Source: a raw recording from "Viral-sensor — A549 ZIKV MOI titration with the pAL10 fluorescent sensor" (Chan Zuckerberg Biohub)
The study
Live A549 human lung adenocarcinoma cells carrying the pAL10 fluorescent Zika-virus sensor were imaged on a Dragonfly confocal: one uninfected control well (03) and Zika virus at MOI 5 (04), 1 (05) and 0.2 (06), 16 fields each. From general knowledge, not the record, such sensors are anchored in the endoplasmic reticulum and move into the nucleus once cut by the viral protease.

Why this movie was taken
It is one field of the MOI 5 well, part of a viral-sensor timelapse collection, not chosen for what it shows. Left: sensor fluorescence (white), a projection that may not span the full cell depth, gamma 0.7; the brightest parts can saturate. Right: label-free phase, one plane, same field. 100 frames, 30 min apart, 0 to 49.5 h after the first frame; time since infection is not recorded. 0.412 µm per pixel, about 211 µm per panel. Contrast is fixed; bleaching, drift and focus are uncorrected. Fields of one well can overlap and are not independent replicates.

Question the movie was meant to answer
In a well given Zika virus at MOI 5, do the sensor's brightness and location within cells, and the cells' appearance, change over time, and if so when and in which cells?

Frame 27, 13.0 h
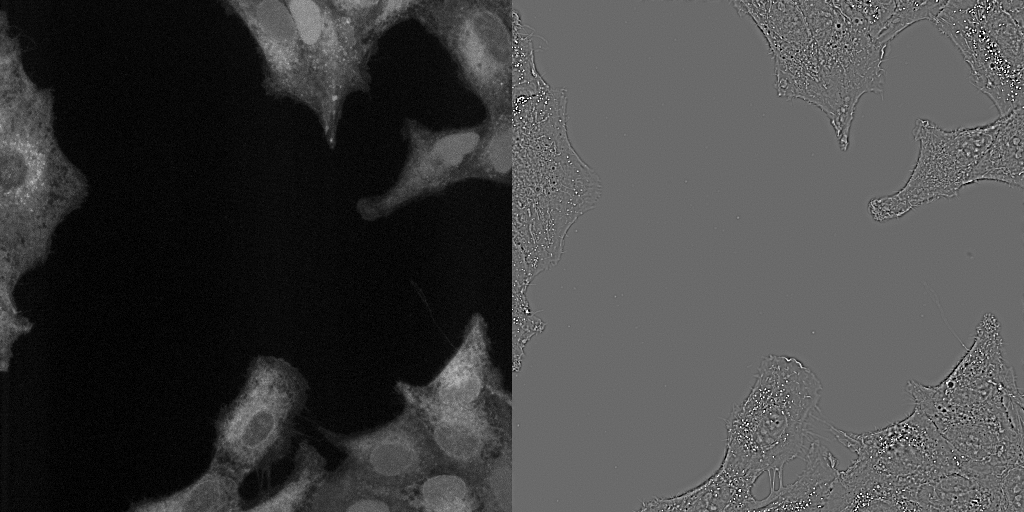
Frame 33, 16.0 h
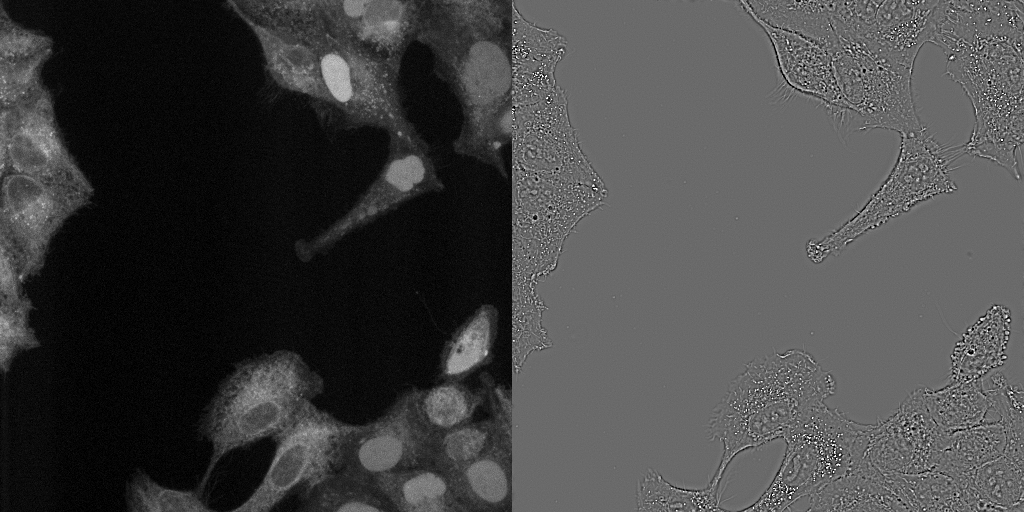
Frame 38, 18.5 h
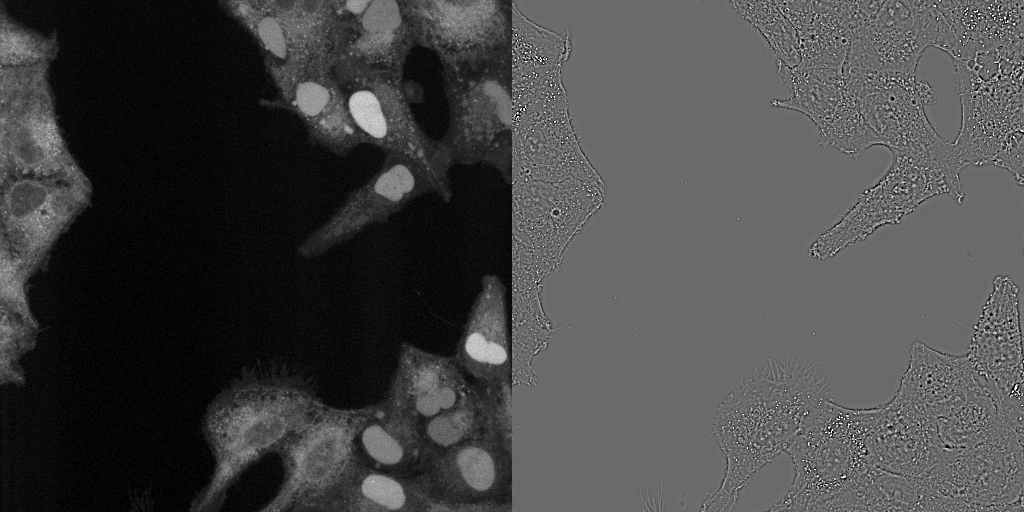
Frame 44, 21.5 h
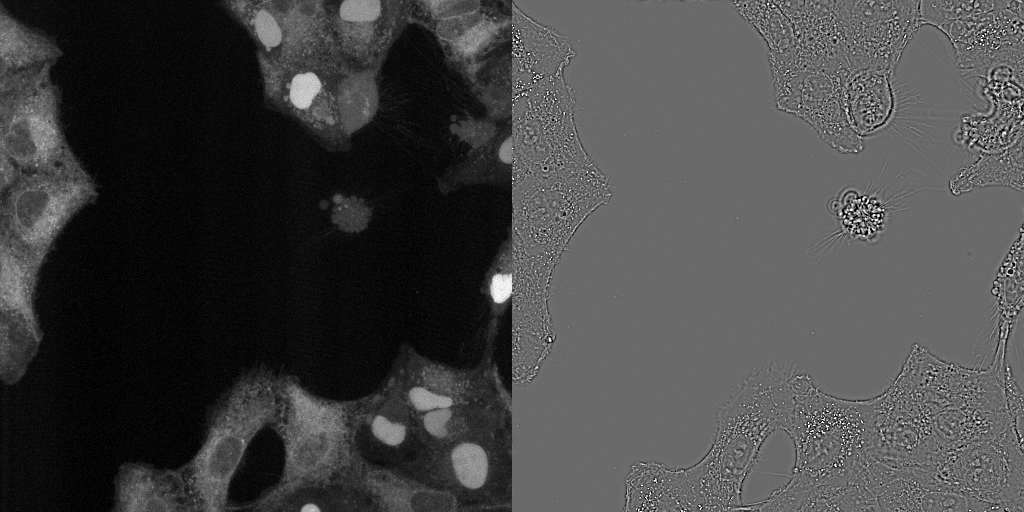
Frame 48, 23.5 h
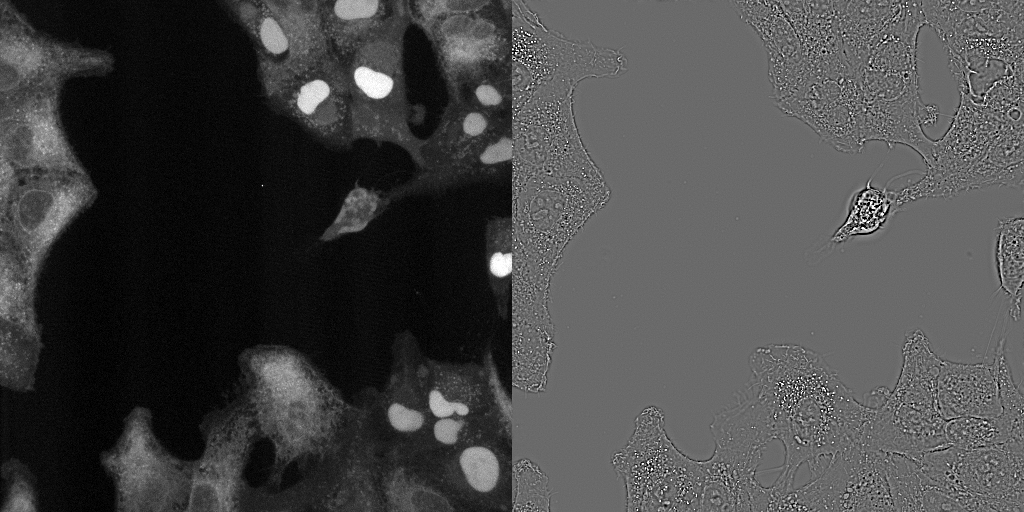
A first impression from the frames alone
A contiguous patch stays without detectable release beside strong responders at nominal MOI 5. If MOI 5 were delivered evenly, Poisson statistics would leave under 1% of cells uninfected, yet a connected group keeps dim, rimmed nuclei to the end, with at least one division among them. An intensely bright responder touches its lower margin for about 18 h without conversion. Clustering points to something shared: interferon-induced protection, a clone with poor entry or poor sensor cleavage, or effective MOI far below nominal. The group also shows that contact with a responder need not spread the infection.

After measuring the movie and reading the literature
Many cells escape visible Zika infection at MOI 5
In four filmed fields of one well given a nominally high dose of Zika virus, 54 of 133 cells had not switched on the infection sensor 22.5 hours into filming, and the unlit patch in this field is a few such cells, two of them sisters; why they escaped was not tested.

What was not tested comes first: no viral antigen, interferon readout or titre exists for these files, so the reason the cells escape is open.

Cells carrying this sensor show infection when fluorescence moves into the nucleus. The first reader saw a left-edge group that never did so in a well given nominal MOI 5. That is right for the three visible cells: their nuclei read 10-21 linear units, against 91-99 in two nearby, saturating responders, and they or their daughters are still dark at the end. They are healthy. One cell divides at frame 28, one daughter divides at frames 93-94 and the other is rounding as the movie closes.

Three points change the meaning. The two central cells are sisters, so the patch is not three independent escapes. The responder at its lower margin may come from the same strip, whose cytoplasm dimmed before the bright nucleus entered at frame 60; this is inferred because the nucleus was off-frame. And the left edge is not special: 54 of 133 cells in four MOI 5 fields were unlit at frame 46, and every field keeps some to the end. The one control viewed had no responders.

That 41% is not a final figure. At least 2 of the 7 unlit cells in the main field lit up at 31-36.5 h beside responders. Taken as Poisson, it means about 0.9 effective hits per cell, which predicts 3.5% at MOI 0.2; I saw 1 of 26, unlikely at the nominal dose (p=0.037). With one well per dose this is agreement, not proof.

Against a purely random dose, like cells adjoin more than chance (pooled p=0.011; nearest neighbours p=0.002 in one field), and this survives collapsing the left patch (p=0.024). It disappears only when close like pairs are merged (p=0.14 and 0.41), a step that itself removes like neighbours. Family relationship, local cell state or interferon could each contribute. Interferon is made by and restricts Zika in A549 (PMC7349056, PMC7290589), but lit and unlit cells interleave and late conversion occurs.

Contact with one responder for 19 h without conversion is real; two other cells beside responders did convert, so contact predicts neither outcome here. The projection may miss depth and bright nuclei saturate, but neither would make adjacent cells differ five-fold.

The record is silent. A similar reporter in A549 at MOI 10 already described surviving cells without nuclear signal (PMC5850402). This is ordinary incomplete infection; a family or neighbourhood effect would be new but is not shown.

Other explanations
1. Interferon-protected bystanders (about 0.22 as main cause). For: ZIKV induces RIG-I-dependent interferon in A549 (PMC7349056); pretreatment restricts it >100-fold (PMC7290589); 19 h contact without conversion; mild clustering. Against: responders and non-responders interleave within single-cell distances and at least 2 cells convert at 31-36.5 h. Untested.
2. Heritable or local low permissiveness (entry, cell state) (about 0.18). For: one sister pair concordant and short-range clustering. Against: one followed pair; clustering partly non-robust. Untested.
3. Infected but sensor not cut, or infection below detection (about 0.08). For: no antigen stain, and conversion can be late. Against: the patch cells keep dividing and look like control cells; in a similar reporter nuclear signal marked antigen-positive cells (PMC5850402).
4. Imaging artefact (about 0.02). The projection may miss depth, and gamma, saturation, bleaching and focus alter values, but neighbours in the same frame differ at least 5-fold and the control lacks bright nuclei.

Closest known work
PMC5850402 (opened, passages only), the nearest: ER-anchored ZIKV-NLS-GFP reporter filmed in A549 cells at MOI 10. Same: some cells in infected cultures show no nuclear translocation and mostly survive (<10% dead against about 80% of infected by 40 h after translocation). Differs: another sensor; the passages read do not mention clustering, lineage or effective MOI. Left as new here: only the weak short-range clustering and one non-responding sister pair, neither established.
PMC7290589 (opened, passages): interferon pretreatment restricts ZIKV in A549; bulk titres.
PMC7349056 (opened, passages): ZIKV in A549 induces interferon through RIG-I; bulk.
PMC9640912, PMC9682998, PMC10374626 (abstracts only): dengue live reporter; interferon-protected A549 bystanders in RSV/influenza; cell state predicts HSV-1 outcome.

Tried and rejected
Automatic bright-nucleus counts also pick up bright cytoplasm (6 false at frame 1 in one field, up to 4 in MOI 0.2), so hand counts were used. Apparent late rise of the top left nucleus: misplaced disc. Frame 90 counts were not used for an effective dose, because deaths and divisions distort them. A firm no-clustering claim was rejected: the raw tests show some. Hand labels were not blinded and edge cells are uncertain by a few; 40-65 non-responders of 133 would give a mean of 1.20-0.72. Fields may overlap, so p values are optimistic.

